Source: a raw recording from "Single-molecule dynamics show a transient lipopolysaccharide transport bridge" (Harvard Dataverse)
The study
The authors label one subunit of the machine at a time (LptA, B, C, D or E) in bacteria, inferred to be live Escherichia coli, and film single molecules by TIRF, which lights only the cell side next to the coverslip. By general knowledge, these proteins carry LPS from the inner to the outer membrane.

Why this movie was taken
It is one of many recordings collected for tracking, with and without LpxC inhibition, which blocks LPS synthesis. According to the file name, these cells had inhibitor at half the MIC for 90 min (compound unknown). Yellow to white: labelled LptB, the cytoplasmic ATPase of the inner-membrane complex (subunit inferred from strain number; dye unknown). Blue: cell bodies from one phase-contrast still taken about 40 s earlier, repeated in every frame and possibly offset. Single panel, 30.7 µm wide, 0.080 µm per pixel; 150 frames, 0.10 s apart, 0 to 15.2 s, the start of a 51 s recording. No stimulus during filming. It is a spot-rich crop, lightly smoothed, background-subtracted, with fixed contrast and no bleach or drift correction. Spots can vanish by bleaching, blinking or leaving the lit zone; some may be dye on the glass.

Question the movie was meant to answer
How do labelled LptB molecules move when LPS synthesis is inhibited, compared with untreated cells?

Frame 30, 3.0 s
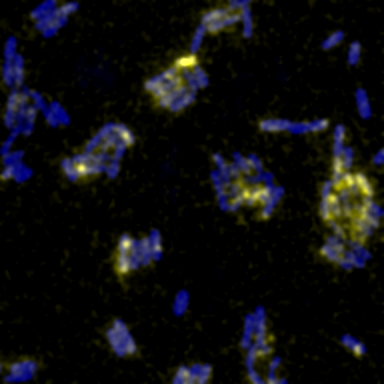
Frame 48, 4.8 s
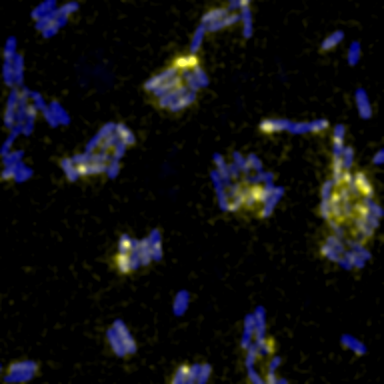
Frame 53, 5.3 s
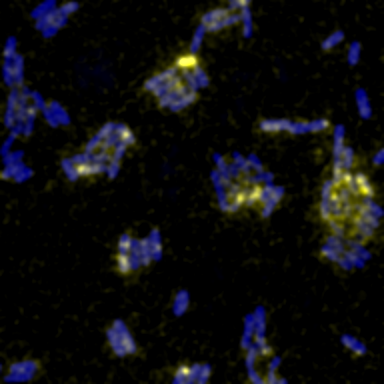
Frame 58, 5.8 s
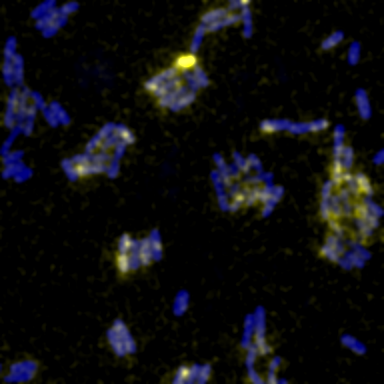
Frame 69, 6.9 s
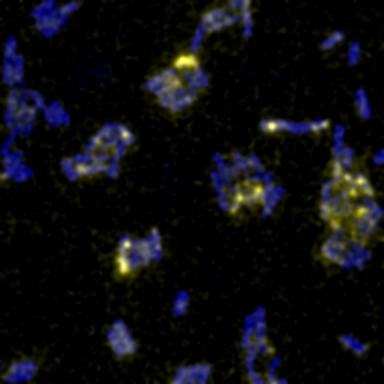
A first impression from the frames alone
New confined LptB spots keep appearing during the recording. Seen: several position-stable spots start after the first frame: long rod right tip (2.7 s), bottom-edge cluster (3.7 s), rightmost rod tip in the side-by-side cluster (6.7 s), central microcolony edge (about 7.6 s), opposite the intense body (9.5 s) and the long rod's inward site (9.6 s). Established: bleaching only removes signal. Inference: fixed clumps that only bleach cannot explain these. LptB must arrive and be held, or dark dye must wake in place. If arrivals dominate, the movie contains the capture rate that a tethering model needs, not only dwell times.

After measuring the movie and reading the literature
New LptB spots: real, but arrivals not shown
Bright spots of the labelled transport protein LptB really do appear part-way through the recording, but a similar number vanish, the same happens without inhibitor, and on average no molecule is seen approaching beforehand, so the spots cannot be read as captures; dye flickering back on is the likeliest cause but was not tested directly.

LptB is the ATPase of the inner-membrane complex that feeds LPS into the transport bridge. If mobile LptB could be seen stopping at fixed sites, these movies would hold an assembly rate. The tests that would settle this, fixed cells with the same dye and sparse raw tracking, could not be run, and the dye is unknown. What follows narrows the cause without proving it.

The spots are real. Six of six named sites step up near the stated times. Four of six fade before the end, and the three measured for position shift by 0.17-0.34 um between brightness levels. A detector finds 34 gains and 37 losses here, against none or one in shuffled frames. All six movies behave alike, including two of two untreated: 194 gains and 215 losses. Onsets are an ordinary, near-balanced feature of these recordings.

Do molecules arrive? A nearby mobile LptB being caught should be visible just before onset. Simulated captures that passed the same detector gave an approach signal of 0.38-0.53 of a spot and in-place switching gave zero. The 117 on-cell gains tested gave 0.015+-0.040. Light in the surrounding ring did not fall (+12+-8), but this test is weak. Its reference depends on a halo I added to the simulated spots, and the ring still rose less than at losses, the direction expected if some onsets are captures (p = 0.12). A first, much stronger version of that difference was mainly bleaching.

Evidence for dye flicker is present but thin. Nineteen of 194 gains return to the place of an earlier loss, about five expected, and three traces return clearly. The other 175 have no recorded earlier loss. Eight of 194 gains lie away from cells; one such site dims partly and recovers by matching steps.

My reading, at 70%, is that most tested onsets are molecules becoming visible where they already are. Dye recovery (50%) and entry from the unlit side (20%) were not separated. Against it, four of six named sites brighten in more than one step, the detector undercounts slow approach, and one of six, opposite the intense body, does look like movement into place. A minority of true captures, perhaps a quarter and by the weaker test up to 45%, is not excluded.

Image processing cannot create these steps, but the spot-rich crop, short excerpt, exposure blur and averaging could inflate counts or hide captures. The reader's either/or was fair, though it left out entry into the lit zone; arrivals dominating is not supported. These counts should not be used as a capture rate. The source paper could not be read. The nearest opened work reports a common dye switching on and off in live E. coli (PMC11301680), so only the LptB counts are new.

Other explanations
- Capture of mobile LptB is the main cause: 0.15. For: opposite the intense body, a spot about 16 px away in frames 91-92 precedes the onset, and the spot shifts 0.34 um (1 of 6 named sites). The long-rod inward onset has another spot about 10 px away beforehand, but that spot was long present. Against: approach test. Limit: the detector found 13 of 96 simulated captures at D 0.02, 51 of 96 at 0.05, against 92 of 96 in-place switches, so slow capture is undercounted.
- Entry from the unlit side or axial movement: 0.20 as main cause. Not separable here; cannot explain events on glass.
- An even mixture, or overlap of molecules already present: 0.13. Multi-step rises and centroid shifts fit this at some sites.
- Noise, drift or frame artefact: under 0.02; shuffles give 0-1 events.
- Inhibitor effect: no support; 2 of 2 untreated movies show it.
- Processing: smoothing, enlargement and static background subtraction cannot make abrupt time-ordered steps. The spot-rich crop does inflate counts, the first 15 of 51 s may miss later behaviour, 100 ms exposure blurs fast movers, clipping limits step sizes, two-dimensional projection of crowded cells can merge molecules, and event averaging can hide a minority of captures.

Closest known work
Nearest opened: PMC11301680 (passages), MutS-HaloTag in live E. coli. TMR switches repeatedly between bright and dark, JFX650 does not, and direct views of mobility transitions are rare. Same: labelled molecules reappearing in live E. coli. Differs: other protein, known dyes. What is left as new is only the count of onsets for LptB in these movies.
- PMC12498426 (passages): cites the source paper for LPS binding extending bridge lifetime; about lifetime, not onset rate.
- PMC11458178 (passages): general citation of the source paper.
- PMC10794137, PMC12738788 (searched for single-molecule terms, no match). PMC13742822 (abstract-length text, no match).
- PMC3144238, PMC3520911 (not opened; abstracts): photoblinking causes overcounting in PALM.

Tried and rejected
- First ring comparison: losses and gains differed by 42 (p < 0.001), apparently showing gained spots drain their surroundings. Null times at the same sites drift by -15 from bleaching; after matched-time correction the difference is 17 (p = 0.12).
- First saturation mask removed bright transient sites such as the bottom-edge spot; relaxed.
- Captures simulated without detector selection gave a weaker approach signal, 0.23-0.28; repeated through the detector.
- Losses show no neighbour afterwards either (-0.047+-0.032), so releases into visible motion are not evident.
- Off-cell events were too few to calibrate the ring (10 gains, +26+-29).
- Rod-tip loss (frame 94) coincides with the rod inward onset (94-97); the kymograph shows no connecting track.
- Dimer counting from step sizes: not pursued because bright spots clip.

